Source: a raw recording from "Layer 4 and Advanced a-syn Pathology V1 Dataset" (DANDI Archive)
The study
Alpha-synuclein preformed fibrils, which seed Lewy-like aggregates, were injected into mouse primary visual cortex (V1), and neuronal calcium was imaged there in vivo 3-6 months later (layer 4) or at 11-13 months (advanced pathology, other mice). The files do not say which mice got fibrils and which, if any, were controls.

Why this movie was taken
It is one of many runs made to follow V1 activity over months. This is a spontaneous run (no stimulus listed) in live Scnn1a-Cre:GCaMP8s mouse 1805, 4 months after injection. GCaMP8s, mainly in layer 4 excitatory neurons, brightens when they fire; it does not label aggregates. Two-photon imaging of one plane, depth not given. Left: fluorescence, fixed contrast. Right: same field, dF/F against each pixel's 30th percentile in this clip, 0% (black) to +113% (white); fine speckle is noise and embossed edges are tissue motion. The 150 frames cover 0-59.6 s, 0.4 s apart, each averaging 4 raw frames (10 Hz; raw 1770-2369 of 3000), so faster events are blurred. Frames are rigidly aligned (shifts up to 2 px) and smoothed; bleaching is not corrected. Scale unknown; the picture may be rotated or mirrored.

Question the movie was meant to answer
Which cells change in calcium signal without a listed stimulus, when and how often, and are any changes shared between cells?

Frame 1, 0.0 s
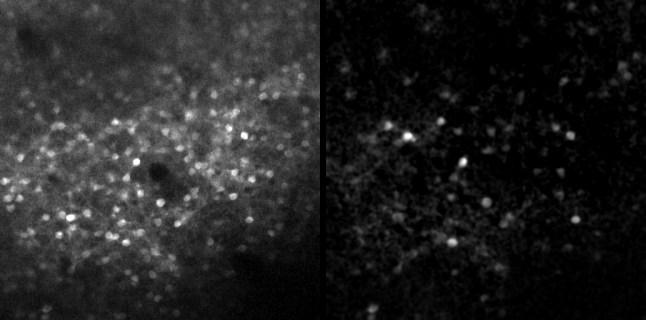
This is a living patch of mouse primary visual cortex in which mainly layer 4 excitatory neurons carry GCaMP8s. These cells receive visual input from the thalamus, excite one another and pass activity on to other layers, while inhibitory neurons, mostly unlabelled here, restrain them. When a neuron spikes, calcium enters through voltage-gated channels and binds the sensor; pumps and exchangers then clear it, so a brief burst leaves a glow outlasting the spikes. With no stimulus listed, activity should reflect ongoing thalamic and recurrent drive and the animal's arousal. The run asks which cells fire, and whether together, in a brain that may contain seeded alpha-synuclein aggregates, which this sensor cannot show.

Labelled somata crowd into a broad band, perhaps where the imaging plane cuts through layer 4, and the dark gap among them is probably a blood vessel. At this moment activity is sparse: roughly ten scattered neurons stand clearly above their own baselines, among them one beside the vessel and a small group farther off, while most cells stay near theirs. Many somata with bright raw fluorescence show little dF/F, so their brightness probably reflects sensor level or resting calcium rather than current firing. One frame cannot tell whether the active cells are rising or decaying, or whether they fired together.

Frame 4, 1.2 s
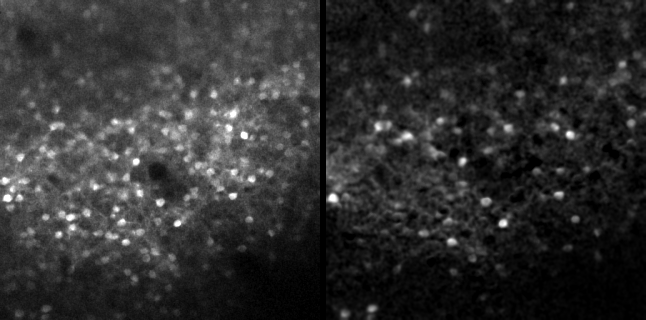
The neurons are exchanging roles within about a second, with no burst across the whole population. The bright cell beside the vessel holds its calcium signal through 0.8 s and is dimmer by 1.2 s, and an active cell in the group farther off also fades, as expected if firing slowed and pumps were clearing calcium. Meanwhile, a neuron beyond the vessel climbs over successive frames, its immediate neighbourhood staying quiet, and a cell at the edge of the band jumps up only at 1.2 s. Another cell emerges beside one already active. These staggered onsets probably reflect separate local inputs more than one shared drive.

At 1.2 s the tissue between the somata brightens by about 14%, and the sparsely labelled tissue by about 10%. This is probably neuropil, axons and dendrites carrying a common input such as an arousal change. The embossed texture comes from a sideways shift of under half a pixel, too small to produce the rise, and the pattern of cells is unchanged, so a depth shift is unlikely.

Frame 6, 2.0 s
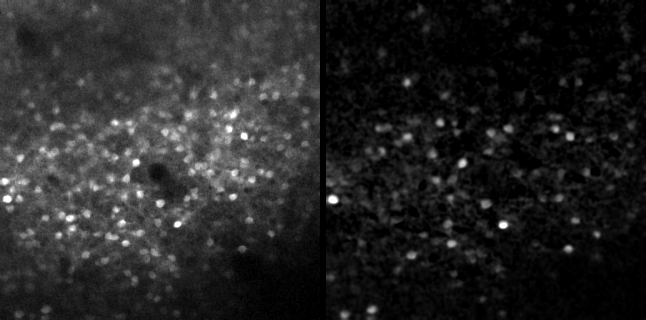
The shared rise between the somata ends while individual neurons carry on. The diffuse signal is still about 11% up at 1.6 s and falls to about 3% by 2.0 s across most of the field. The tissue sits less than half a pixel from its mean position throughout, and the pattern of cells does not change, so the loss is better explained by a short volley in axons and dendrites ending and its calcium clearing than by tissue settling back.

Several neurons, including one beside the vessel and the brightest one beyond it, stay high through this change, so their calcium signals are not simply by-products of the background. A neighbouring pair is already fading at 1.6 s, while the background is still raised, consistent with slower firing and calcium clearance. In contrast, a cell at the band's sparse margin appears at 1.6 s and strengthens by 2.0 s as its surroundings darken, and another on the same margin emerges at 2.0 s. These opposite courses probably reflect different inputs to separate cells.

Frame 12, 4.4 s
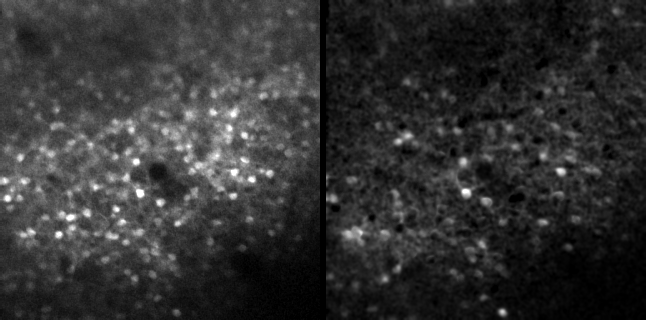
A second field-wide rise now builds on continuing single-cell activity. From 2.0 to 3.6 s, neurons follow separate courses. The brightest cell beyond the vessel fades steadily, as expected when firing slows and calcium is cleared, while another in the band jumps at 2.8 s, brightens again at 3.6 s and then declines, suggesting renewed firing. Two adjacent neurons stay raised together from about 2.8 s, perhaps through shared input.

At 4.0 s the tissue between somata brightens, most clearly in one part of the band, and by 4.4 s the rise has spread widely, to about 16% in the band and 9% in the sparse tissue, while a small cluster strengthens. Tissue movement is slight, so real neuropil activity, perhaps arousal-related, is the likelier cause. Cell-sized dark holes open at 4.4 s; most lie on labelled somata that stay at or just below their usual level, so they are probably neurons not joining in, seen against a brighter surround. A cell beside the vessel jumps at 2.8 s and again at 4.4 s, probably two bursts.

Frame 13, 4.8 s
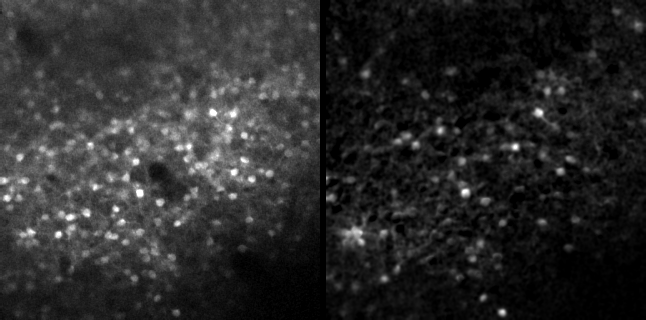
As the shared rise runs down, about ten neurons scattered through the field brighten almost together, the clearest near-synchronous onset so far. They start to rise at 4.4 s, stand clearly above their surroundings at 4.8 s, and are far enough apart that a common input to the region is more likely than excitation between neighbours. Around them the diffuse signal halves within 0.4 s, probably as neuropil calcium clears. The vessel keeps its shape and the pattern of cells is unchanged, so these onsets are unlikely to come from a new imaging depth.

One newly bright neuron in the band shows a process leaving its soma, and another has faint extensions on either side. Calcium entering dendrites as spikes travel back from the soma would look like this. The cluster far from the vessel stays raised and now has fine rays around it, perhaps active dendrites of neighbouring cells. Beside the vessel, the brightest neuron stays high while its neighbour fades, so their courses separate.

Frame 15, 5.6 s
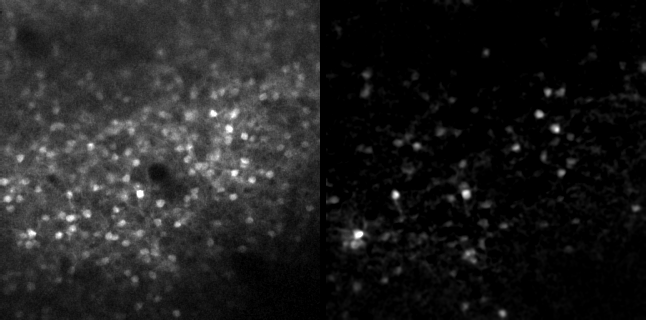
Single neurons keep firing after the shared rise has drained away, which supports the view that the newly raised cells were real. The neuron with the process stays above baseline through 5.6 s while the process itself fades, and the one with faint extensions declines stepwise. Such persistence fits calcium clearing after a burst better than a momentary tissue shift.

New activity begins against the quieter background. A neuron near the far end of that earlier process is faint at 5.2 s and bright at 5.6 s, so that process could belong to either cell. Another, across the vessel, jumps at 5.6 s with a thin process attached, probably a dendrite carrying calcium from back-propagating spikes. The persistently bright cell beside the vessel now shows a similar, roughly parallel process, and the vessel's outline has not changed, so a depth shift is an unlikely source of either.

In the rayed cluster, one neuron brightens while its neighbours fade: the members did not share a single time course.

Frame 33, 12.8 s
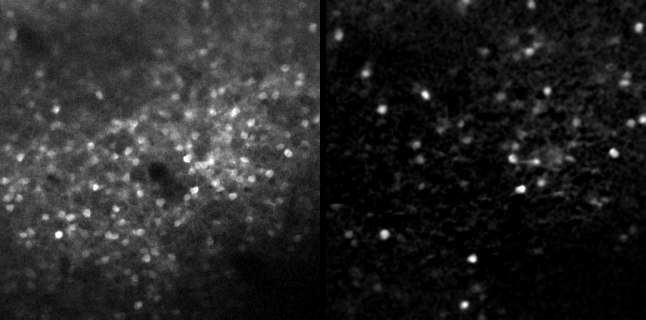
Activity moves from one set of neurons to another, and some cells now fire in long episodes. By 6.8 s the two cells with processes near the vessel have largely faded, and the rayed cluster fades over the next few seconds. A neuron close to that cluster rises by 6.4 s and holds to 12.8 s. In fly neurons GCaMP8s loses half its signal in about 0.2 s [PMC10060165], so this cell probably kept spiking.

Three well-separated neurons on the sparse margin and two at the band's far end then rise against a quiet background. The margin neurons and one far-end neuron jump together at 8.8 s; the other far-end neuron, with a process, climbs from 8.0 s. Common input to separate cells is likelier than neighbour-to-neighbour excitation. Both far-end cells run down from about 11 s, the one with the process faster. Near the vessel, one neuron peaks at 11.6 s and dims as its neighbour brightens.

Diffuse signal comes and goes at 11.6 and 12.8 s, only weakly. A hazy patch present since about 10 s is more local, perhaps active dendrites or an out-of-focus cell.

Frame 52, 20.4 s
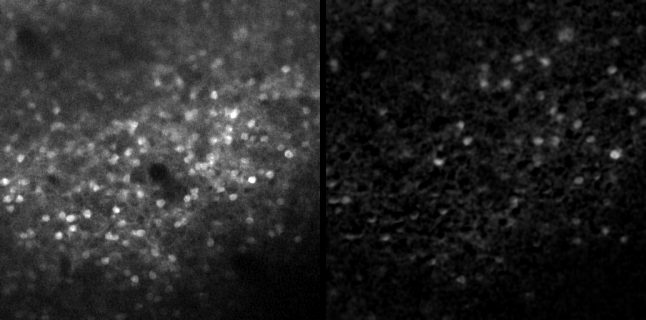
The layer 4 neurons that had been firing for seconds now fall quiet, leaving a sparser and weaker pattern. Of the three neurons on the band's sparse margin that rose together, one is already down by about 13.5 s; the other two run down between 14.4 and 16.4 s, and the first flares again briefly at 16.8 s. Two neurons beside the vessel and two toward the weakly labelled tissue, all still bright at 15.2 s, also fall over the next second or two. Such a shared decline in separate cells suggests a common drive weakened, perhaps with arousal.

Firing does not stop. A neuron in the band flares at 17.6 s, probably in a brief burst, peaks at 18.0 s and is much dimmer by 19.2 s as calcium clears. A neuron at the band's edge, the same far-end cell that jumped earlier, dims but never goes dark, then rises again by 20.4 s.

The process near the vessel and the hazy patch vanish by 14.0 s while a soma at the process's end brightens, so they do not simply track that soma. Embossing returns at 20.4 s, making the faint new cells uncertain.

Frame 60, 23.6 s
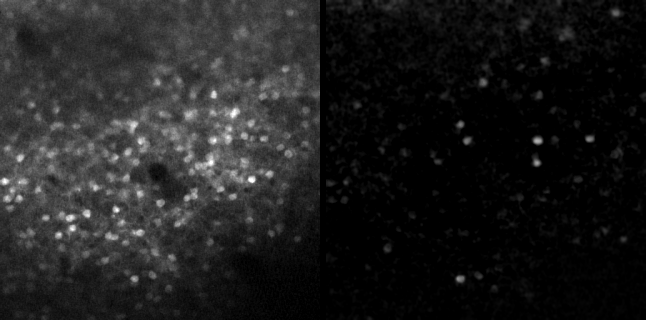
A few neurons fire at nearly the same time while the rest of the population stays quiet. Between 20.8 and 21.6 s, two neighbouring cells near the band's sparse margin and two closely spaced cells deeper in the band brighten together, three of them from an already raised level. Motion texture is fading and the background is dark, so firing explains this better than displacement. Shared input or recurrent excitation could link the cells, although one coincidence cannot show which. Another neuron follows, brightening at 22.0 s and peaking at 22.4 s, so recruitment is staggered.

By 23.6 s these cells dim but remain above baseline, the pair deeper in the band more strongly, probably as firing slows and calcium clears.

Other neurons keep their own timing. A cluster at the opposite end of the band from the far-end edge cell flares at 20.8 s, partly under motion, and largely fades by 23.2 s, while that bright edge cell declines. Several faint cells from 20.4 s also disappear as the motion settles, so they remain doubtful as firing.

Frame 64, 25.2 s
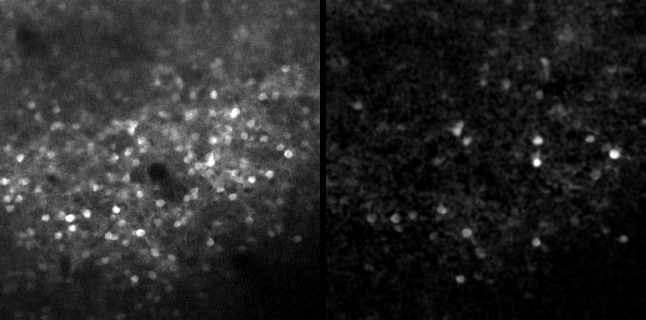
The layer 4 population is becoming more active again, through staggered firing in single cells over a slowly rising background. In the pair deeper in the band, one neuron holds a nearly steady signal while its close neighbour brightens from 24.4 s to 25.2 s. This weakens the idea of one shared input: the second cell probably received extra drive or fired more. Toward the band's far end, the neuron that followed the group at 22.4 s flares a second time at 24.4 s and is dim by 25.2 s, just as the nearby edge cell, bright at 20.4 s and faint since, jumps to the brightest signal in the field. They take turns rather than fire together, and each is firing repeatedly.

Two neurons on the near side of these have faded by 24.4 s and rise again at 25.2 s, and several scattered cells across the vessel emerge with them. Shared drive is plausible. Signal between somata has also climbed over about a second, more gradually than in the earlier surges, which fits growing neuropil activity; the tissue barely moves.

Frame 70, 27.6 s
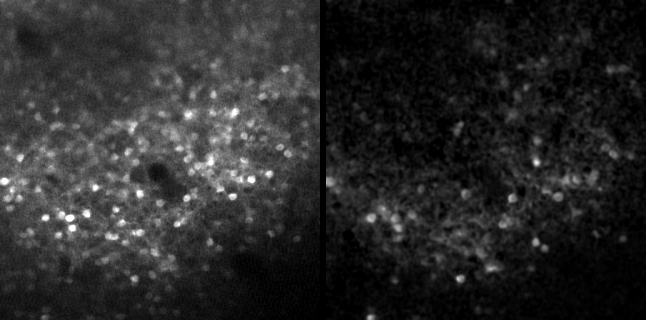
The layer 4 network shifts from isolated firing to a regional rise that takes in neuropil and several somata together. The far-end neuron that was brightest at 25.2 s declines over about two seconds, probably as firing slows and calcium clears. In the pair deeper in the band, both cells fade, but one stays clearly brighter, so they again separate.

Signal between somata starts climbing by 26.0 s in the part of the band below the vessel, dips at 26.8 s, and strengthens and spreads to 27.6 s, reaching about 8% across the band while the sparsely labelled tissue gains only about 2%. Two neighbouring somata brighten there by 26.4 s and persist. A cell below the vessel, already active at 25.2 s, brightens again at 27.2 s, then others near it and toward the far end at 27.6 s. This staggered recruitment fits a shared local or thalamic drive. One round soma below the vessel dims from 26.0 s against the trend. The tissue moves little, and a depth change would not favour one region, so neuropil activity is the better reading.

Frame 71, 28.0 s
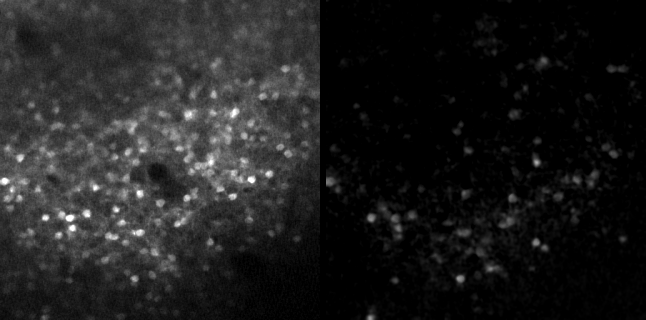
The shared rise drains away within 0.4 s, but many neurons keep their calcium signal. The diffuse signal falls from about 8% above to 6% below its typical level in the band, and the sparse tissue falls too, along with the fine filaments and dark holes among the somata. The tissue does not visibly move and the pattern of cells stays the same, so the loss is probably a neuropil volley ending and its calcium clearing. A weak residue stays in the band below the vessel, which supports some regional activity there.

The neighbouring pair beyond the vessel and the cluster across the band from it persist, only dimmer, as do the cell below the vessel and several late recruits toward the far end. Part of their dimming is probably lost neuropil light, and their survival strengthens the case that they fired.

Two touching cells below the vessel and one above it now stand out as the background falls, so they probably fired. In another adjoining pair, one cell dims while its partner holds, so even touching neurons separate.

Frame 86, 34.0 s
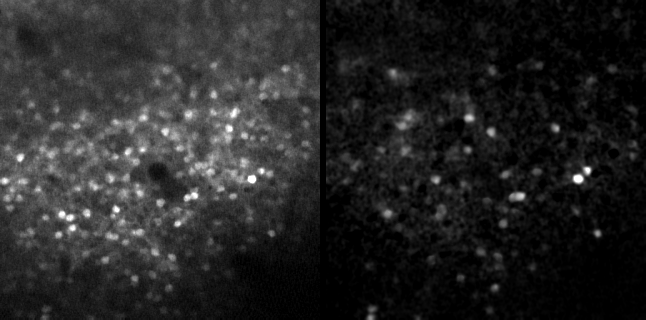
The layer 4 population goes quiet, then rebuilds activity through a different set of neurons. At 28.4 s the whole band is at its dimmest of the clip, about 16% below its typical level, and the cluster and most late recruits fade by 31.2 s, as expected if their drive ended and calcium cleared. Against that quiet, a neuron beside the vessel climbs from 30.0 s, peaks at 30.8 s and declines. As it does, two cells toward the band's sparse margin brighten between 32.0 and 32.8 s and stay bright: a handover, though sequence alone does not show that one drives the others.

On the vessel's other side, a neuron jumps at 31.6 s and is very bright from 32.0 to 34.0 s, too sustained for a single brief burst; its neighbour climbs from 33.2 s. In a touching pair nearer the vessel, both cells glow weakly until one jumps at 33.6 s. Another cell flares at 30.0 s, fades by 31.2 s, then rises twice more.

Diffuse signal comes and goes at 30.0, 32.0 and 34.0 s. The dark holes at 34.0 s mostly mark labelled somata that stay quiet.

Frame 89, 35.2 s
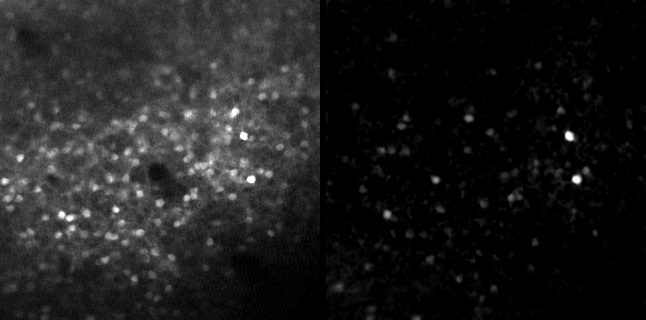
One neuron starts firing strongly while a shared rise ends around it. Beyond the vessel, in the same part of the band as the sustained brightest cell, a soma near baseline at 34.4 s jumps by 34.8 s and stays bright at 35.2 s. Embossing accompanies its onset, but its brightness on the settled, dark background favours a spike burst over displacement. The sustained cell stays high, though its onset was seconds earlier, so the two overlap without starting together.

A third neuron close to the new one starts to fade at 34.4 s and drops at 34.8 s, consistent with calcium clearance. The touching pair near the vessel also weakens. The neighbour of the brightest cell, which climbed from 33.2 s, peaks at 34.0 s and fades away over about a second, a smooth rise and fall that looks like a real burst.

Diffuse signal drains between 34.8 and 35.2 s. One hazy patch reduces to two dim somata, so part of it was probably cellular. Several cells across the vessel survive, supporting ongoing activity there.

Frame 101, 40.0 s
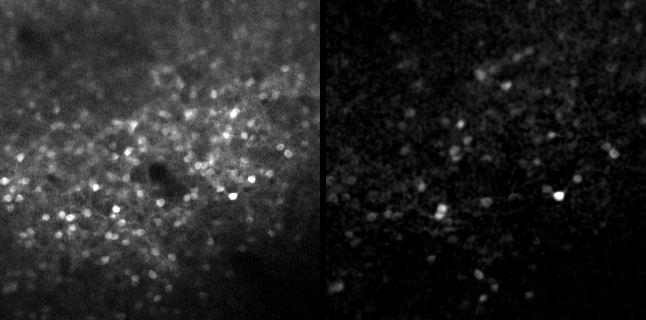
Firing passes to new neurons as the two brightest cells beyond the vessel run down together. Despite starting seconds apart, both decline from about 36.0 s, probably as spiking slows and calcium clears; one is a trace by 38.4 s while the other lingers.

Near the lingering cell, a third neuron emerges at 36.8 s, holds a moderate signal for about two seconds, then more than doubles at 39.2 s and is the field's brightest by 40.0 s. These two steps suggest weak continuing firing followed by a stronger burst. Across the vessel, a neuron jumps at 36.8 s and stays raised; its touching partner is clear by 40.0 s. Another neuron, at the opposite end of the band, peaks at 36.8 s but fades within about two seconds. Embossing accompanies these onsets, but the cells remain on the dark background at 37.6 s, favouring firing.

From 39.2 s, diffuse signal and a hazy streak spread into the sparsely labelled tissue while the pattern of cells stays unchanged, which favours neuropil activity over a depth shift. The somata new beside the streak remain unproven.

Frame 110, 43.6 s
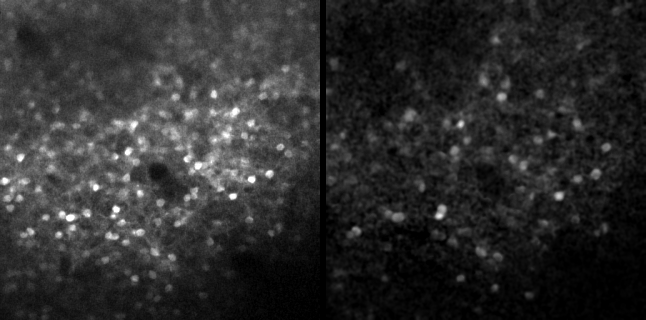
The neuron that became brightest near the vessel now holds its peak, then runs down, while the touching pair across the vessel stays active. The first is still very bright at 42.4 s and clearly dimmer by 43.2 s, probably as firing slows and calcium clears. Both cells of the pair outlast it, so they probably keep spiking. Another neuron, between the vessel and the sparse margin, dips and then jumps at 42.0 s on a dark background, as renewed firing would. The doubtful soma beside the hazy streak brightens again at 41.6-42.4 s as the streak vanishes, which favours real firing.

Diffuse signal behaves in two ways. At 42.4 s it rises locally below the vessel, together with two close somata, and drains by 43.2 s. At 43.6 s it spreads across the band and sparse tissue by about 10% while the tissue holds still and the pattern of cells is unchanged, which favours shared neuropil activity, perhaps arousal-related. Signal within the vessel rises by a similar fraction, as out-of-focus light from surrounding neuropil would. Several cells new at 43.6 s may be recruits, but must outlast the haze to count.

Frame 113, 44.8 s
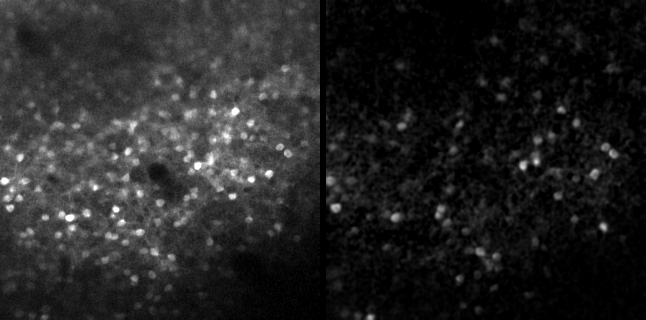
The shared rise drains while a new set of neurons takes over. Diffuse signal falls stepwise over about 1.2 s, slower than the 0.4 s collapse at 28.0 s, which fits neuropil calcium clearing. The tissue shifts sideways by about half a pixel at 44.0 s, which gives embossing but is too little to cause the loss.

A cluster of somata toward the more weakly labelled tissue fades alongside the haze but remains visible at 44.8 s, so those cells probably did fire. The touching pair across the vessel also dims, its long episode apparently ending.

Against this decline, a neuron beyond the vessel climbs through every frame, and its close neighbour follows at 44.4 s and is bright by 44.8 s. That staggered start suggests local shared input or one exciting the other, though order alone cannot show it. A cell on the sparse margin also climbs steadily, and the recurring edge cell near the far end stands out again at 44.8 s, as does a neuron at the opposite end of the band.

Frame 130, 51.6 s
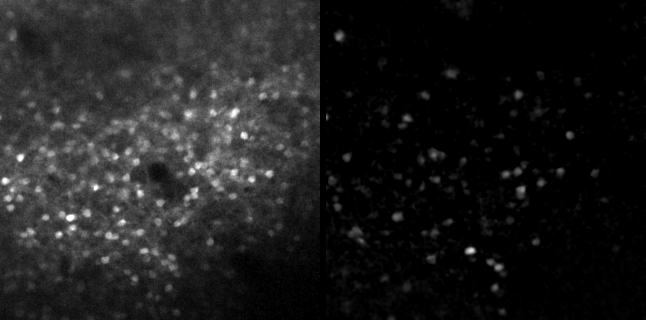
A row of adjoining neurons near the band's edge becomes the most persistent active group, firing in overlapping but unequal episodes. Several of its cells are visible by 46.0 s, and one end strengthens at 47.2 s, dips at 48.0 s and peaks at 50.4 s. By 51.6 s that end has dimmed and a cell at the other end is brightest. Shared input probably drives the row, with each cell adding its own timing.

The pair that rose beyond the vessel runs down unequally, one member lasting to 47.2 s. A neuron across the vessel brightens by 49.2 s, and two beside it flare by 50.4 s; all three are weak at 51.6 s, as brief bursts and calcium clearance would produce.

Diffuse signal is widespread at 47.2 s but confined to the labelled band by 50.4 s, about 6% up there while the sparse tissue is slightly down, which favours layer 4 neuropil activity. Its loss by 51.6 s coincides with many cells dimming while the pattern of cells is unchanged, so a common drive probably weakened. One neuron in the weakly labelled tissue brightens against this decline.

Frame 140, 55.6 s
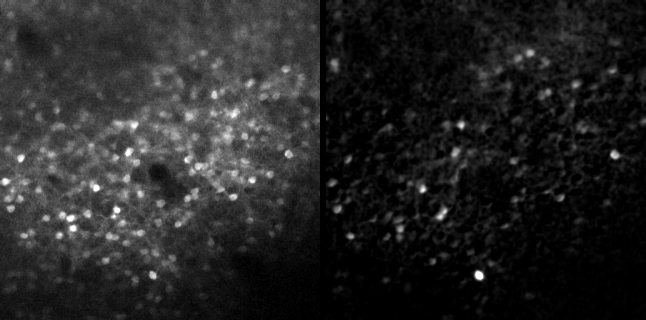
The row near the band's edge passes its strongest firing to an adjoining neuron, while another group activates along the opposite margin. The row's brightest cell at 51.6 s is fading by 52.4 s, as a nearby soma jumps; it peaks at about 53 s, dips at 54.4 s and peaks again at 55.2 s, probably two bursts. The neuron in weakly labelled tissue stays up to 53.2 s, then fades by 54.4 s. Within the cluster that showed rays at 4.8 s, one site flares again at 52.8 s.

On the opposite margin, one soma appears at 52.8 s and persists, two others stand out by 53.6 s, and another joins at 54.4 s. Their staggered, unequal courses suggest related local input rather than one synchronous burst. The edge cell climbs again from 54.0 s.

Below the vessel, the site of the touching pair climbs steadily from 54.4 s to 55.6 s, as renewed firing would. A thin process appears near it by 55.6 s, perhaps a calcium-filled dendrite. Embossing is strongest from 52 to 56 s but reflects a sideways shift of only about 0.6 pixel, so just the faintest somata at 55.6 s remain doubtful.

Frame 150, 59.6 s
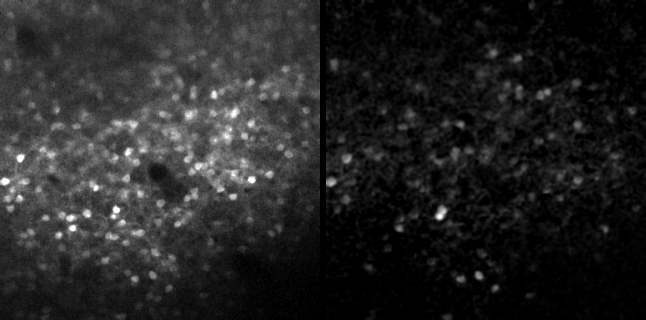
The layer 4 population hands firing on once more, ending the clip with one strong long-lasting site and many weak cells. Haze clears by 57.6 s, yet a soma beside the thin process stays raised on the very dark background at 57.6-58.4 s, supporting real firing; the process is gone by then, as dendritic calcium clearing would also produce. The neuron that took over from the row, at its peak at 55.2 s, runs down gradually to the end as two flanking cells emerge weakly. The far-side edge cell fades over about three seconds, probably through slower firing and calcium clearance.

On the opposite margin, one soma drops out while another appears at 57.6 s and lasts, and a touching pair goes from unequal to equal. At the end of the band away from the edge cell, a neuron flares at 58.0 s with haze around it. Below the vessel, the brightest site persists throughout, probably through repeated spiking.

Diffuse signal returns across the band by 59.6 s, with none in the sparse tissue, so neuropil activity is plausible. Handovers between cells remain staggered to the end.

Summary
Layer 4 neurons receive thalamic input and excite one another. Their spikes let calcium in, GCaMP8s brightens, and clearance dims it again. Over this minute, firing passed between small, changing sets of cells. About ten scattered neurons were active at 0.0 s, and about ten more brightened nearly together at 4.8 s. Separated cells on the sparse margin and at the far end jumped together at 8.8 s and fired for seconds, in a busy phase that ended by 16.8 s. A few cells brightened almost together at 20.8-21.6 s. Activity then rebuilt into a regional rise with several somata, peaking near 27.6 s and draining to the clip's dimmest point at 28.4 s. After that lull, single neurons beyond the vessel dominated in turn, one stepping up at 36.8 and 39.2 s. Haze spread at 43.6 s, a row of adjoining cells was active at 46-52 s, and a touching pair's site was bright again by the end. The diffuse rises were probably neuropil activity: the tissue moved by less than a pixel and the pattern of cells hardly changed.

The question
The movie largely answers it. Of 367 candidate sites, 173 rose at least once more than 35% above the tissue around them, without a listed stimulus. At that threshold 98 did so once, 47 twice and 28 three times or more; the typical episode lasted about 3 s and about a quarter lasted over 5 s. Some cells clearly recur: an edge cell fired near 9, 20, 25, 45 and 55 s. At any moment only 3 to 24 sites were active, more in the first 16 s than later. Sharing was real but loose. Onsets coincided somewhat more than chance, at most ten sites in one frame (4.8 s, against eight or fewer in 95% of shuffled records), and no burst took in all cells. Correlated pairs were about twice as common as chance among touching neurons, but also in excess across the field, so sharing was not only local. Field-wide rises at 4.4 and 43.6 s and the regional one at 27.6 s were probably neural. Nothing here shows an effect of pathology.

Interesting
First, touching neurons shared episodes but often separated in brightness and duration, while some well-separated neurons, such as three on the sparse margin from 8.8 to 16 s, followed nearly the same course (correlations of 0.9 or more). This could mean common input reaching scattered cells, with cell-specific drive added. I am confident of the pattern over this one minute, less of its cause. Longer recordings with pupil and running records would test it.

Second, diffuse rises of about 8-16% came and went within a second or so. Visual cortex neuropil elsewhere is coherent over at least 200 micrometres [PMC5519560]. The rises keep their size when residual shifts are corrected, and one at 27.6 s was regional. Signal inside the vessel changes with them, as out-of-focus light would make it, so some leaks into somata too. A depth shift of a few micrometres, which changes soma brightness relatively little [PMC7318612], cannot be fully excluded; a second, calcium-independent label would settle it.

Third, some somata stay bright in raw fluorescence yet often show little dF/F. They may carry more sensor, hold high resting calcium, or fire so steadily that the percentile baseline hides it. I cannot choose. A calcium-independent reference label or lifetime imaging of a suitable sensor, then matched aggregate staining, could.

